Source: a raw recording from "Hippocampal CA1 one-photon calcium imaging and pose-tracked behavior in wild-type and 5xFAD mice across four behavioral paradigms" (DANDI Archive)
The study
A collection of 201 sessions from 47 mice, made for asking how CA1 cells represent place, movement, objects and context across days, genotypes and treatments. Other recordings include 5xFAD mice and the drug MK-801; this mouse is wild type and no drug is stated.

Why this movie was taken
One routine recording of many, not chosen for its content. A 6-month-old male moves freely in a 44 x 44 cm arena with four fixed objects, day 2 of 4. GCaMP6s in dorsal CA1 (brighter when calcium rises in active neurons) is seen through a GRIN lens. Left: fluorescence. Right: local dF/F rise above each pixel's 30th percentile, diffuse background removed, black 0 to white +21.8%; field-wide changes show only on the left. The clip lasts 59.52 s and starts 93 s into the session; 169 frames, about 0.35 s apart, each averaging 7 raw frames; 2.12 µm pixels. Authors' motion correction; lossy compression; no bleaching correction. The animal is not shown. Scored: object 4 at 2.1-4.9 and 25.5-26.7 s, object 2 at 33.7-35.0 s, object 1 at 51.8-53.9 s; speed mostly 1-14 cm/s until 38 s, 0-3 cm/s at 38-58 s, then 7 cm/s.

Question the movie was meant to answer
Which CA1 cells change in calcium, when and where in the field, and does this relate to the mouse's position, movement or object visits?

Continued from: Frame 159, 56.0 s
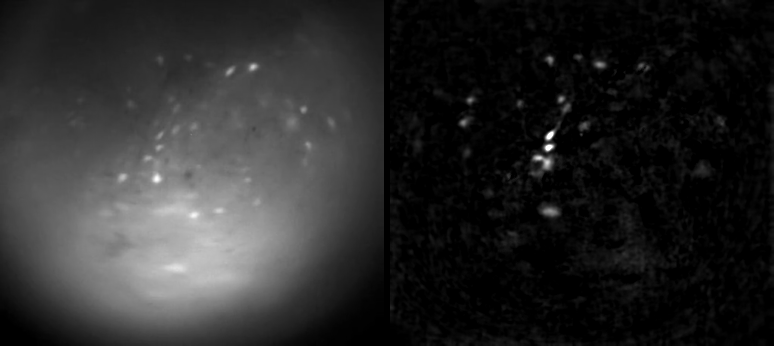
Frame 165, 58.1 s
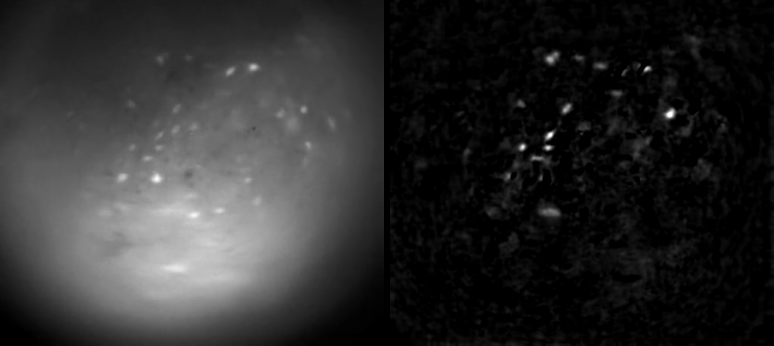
CA1 activity leaves the tight cluster and appears in scattered neurons as the mouse's pause ends. The soma beneath the upper one has been dimming since about 55.6 s, the upper soma itself weakens only from 57.4 s, and the rest of the cluster thins into arcs, fitting calcium clearance after firing. The linking process fades sooner, but the spot at its far end grows into a distinct oval, so that spot may be a second soma rather than dendrite.

A far-left neuron bursts briefly, strong by 56.3 s and nearly gone by 57.7 s. A soma left of the cluster brightens at 57.7 s, then one on the far right at 58.1 s. Both gain bodies in raw fluorescence while bright neighbours stay in place, favouring calcium entry. Neither is new: the left one sits where a band cell fired at 13.8 and 15.9 s, and the right one where a cell was strong at 0.0 and 17.0 s. The mouse had been moving at both earlier right-hand fades or peaks only in part, near 2 and 8 cm/s, so speed alone does not explain that neuron, and a revisited position remains possible.

Streaks at the upper right and fragments below the cluster suggest that a small tissue or focus shift exaggerates the handover. No object visit is scored.

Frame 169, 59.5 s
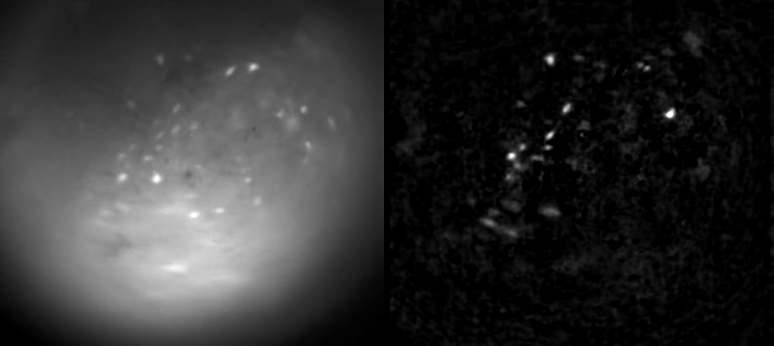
CA1 activity shifts to another neuron as the mouse moves off again. This cell, just below and left of the soma that brightened at 57.7 s, is not distinguishable at 58.8 s, appears at 59.2 s and is strong by 59.5 s. A new body appears with it in raw fluorescence while bright neighbours stay in place, so a fresh burst is likely. The earlier soma falls to about half of its 57.7 s level by 58.8 s and then holds, which fits calcium clearance after a short burst, though focus may have shaped its loss too.

The far-right neuron stays at the top of the scale, which fits continued spiking or slow decay, while the old cluster dims further. The spot at the far end of the linking process strengthens slightly as that process is lost, supporting a separate soma.

Raw fluorescence brightens across the whole field as speed rises to 7 cm/s, reversing the dimming of the pause. Elongated lower-left signals rise with the new burst. They lie beside a dark shadow, probably a vessel, so tissue shift as movement resumes is as plausible as deeper cells or neuropil. No object visit is scored; movement or position could contribute, but one passage cannot establish tuning.

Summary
Dorsal CA1 pyramidal cells receive input from CA3 and entorhinal cortex. They fire in bursts, calcium enters, and GCaMP6s reports it with a decay of a second or more. Over this minute activity stayed sparse and passed between small groups, with several cells firing more than once. The strong upper-right cell and far-left group faded by about 3 s. Neurons along the central band then took turns from 7 to 17 s, and an upper-right neuron led from about 18 to 22 s. Single cells burst at 28.0 and 35.8 s. As the mouse slowed, a tight central-left cluster fired together at 38.6-39.0 s. One member stayed bright while its neighbours fell by 42.2 s, and the group rose again, more strongly, at 45.0-46.1 s. It then decayed unevenly, and its upper soma burst again by 54.9 s. As movement resumed near 58 s, activity moved to scattered cells, some of them active earlier. Beneath these local events, raw fluorescence of the whole field rose and fell with running speed. Small focus or tissue shifts, clearest near 8.5, 41.1 and 50.3 s, exaggerated several handovers.

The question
The movie answers this partly. It shows which cells change, where and when: bursts at 9.6, 28.0 and 35.8 s, and the repeated cluster activity at 39.0 and 46.1 s, still strong in one neuron at 42.2 s. Movement shows its clearest link in the diffuse signal: averaged over 2 s, whole-field fluorescence correlates with speed at about 0.8, and brightness drops by about a fifth from the last run into the pause. The number of strongly raised sites does not follow speed. The cluster was most active during the 38-58 s slow period, but one pause cannot separate low speed from position. No new strong burst can be tied to an object. The elongated upper-right soma doubled at 34.0 s during the object 2 visit, but it was already raised and had been active at 18-22 and 30-32 s without one; weaker rises at 4-5 and 26.6 s fell within object 4 visits, the last alongside a likely shift. Two onsets, at 18.1 and 35.8 s, came at or just after centre crossings, but the 35.8 s cell also fired by the wall. Only zones are scored, so place tuning cannot be judged.

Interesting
First, neighbouring cells in the cluster rose together twice about 7 s apart, yet decayed separately. They may share input but differ in excitability, or reactivate during rest. In other work with better optical separation, CA1 cells with similar place or object tuning were not clustered, and earlier reports of clusters may reflect signal bleeding between neighbours (PMC12933062), so scatter is a serious alternative. I am fairly confident of the co-activation, less so of its size, and unsure of the cause. Source-separated traces across many pauses, with shuffled controls and a simultaneous field potential to detect ripples, would test this.

Second, individual neurons returned. A right-hand neuron was strong at 0.0, 17.0 and 58.1-59.5 s at the same place, with weaker rises near 8 and 38 s, and the cluster's upper soma fired at 15.6, 35.8, 45 and 54.9 s. They could be place cells whose fields the mouse re-entered. The match in location is good, but the interpretation is a guess. Mapping their events onto tracked position across the session would test it.

Third, the field-wide brightness that follows speed also appears in five other recordings of wild-type mice (correlations about 0.45-0.6). It could be neuropil and out-of-focus calcium driven by locomotion, or blood flow or focus changing with movement; image sharpness does not explain it here. I am fairly confident of the relation and unsure of its source. Recording a calcium-independent reference channel beside GCaMP6s would separate these.

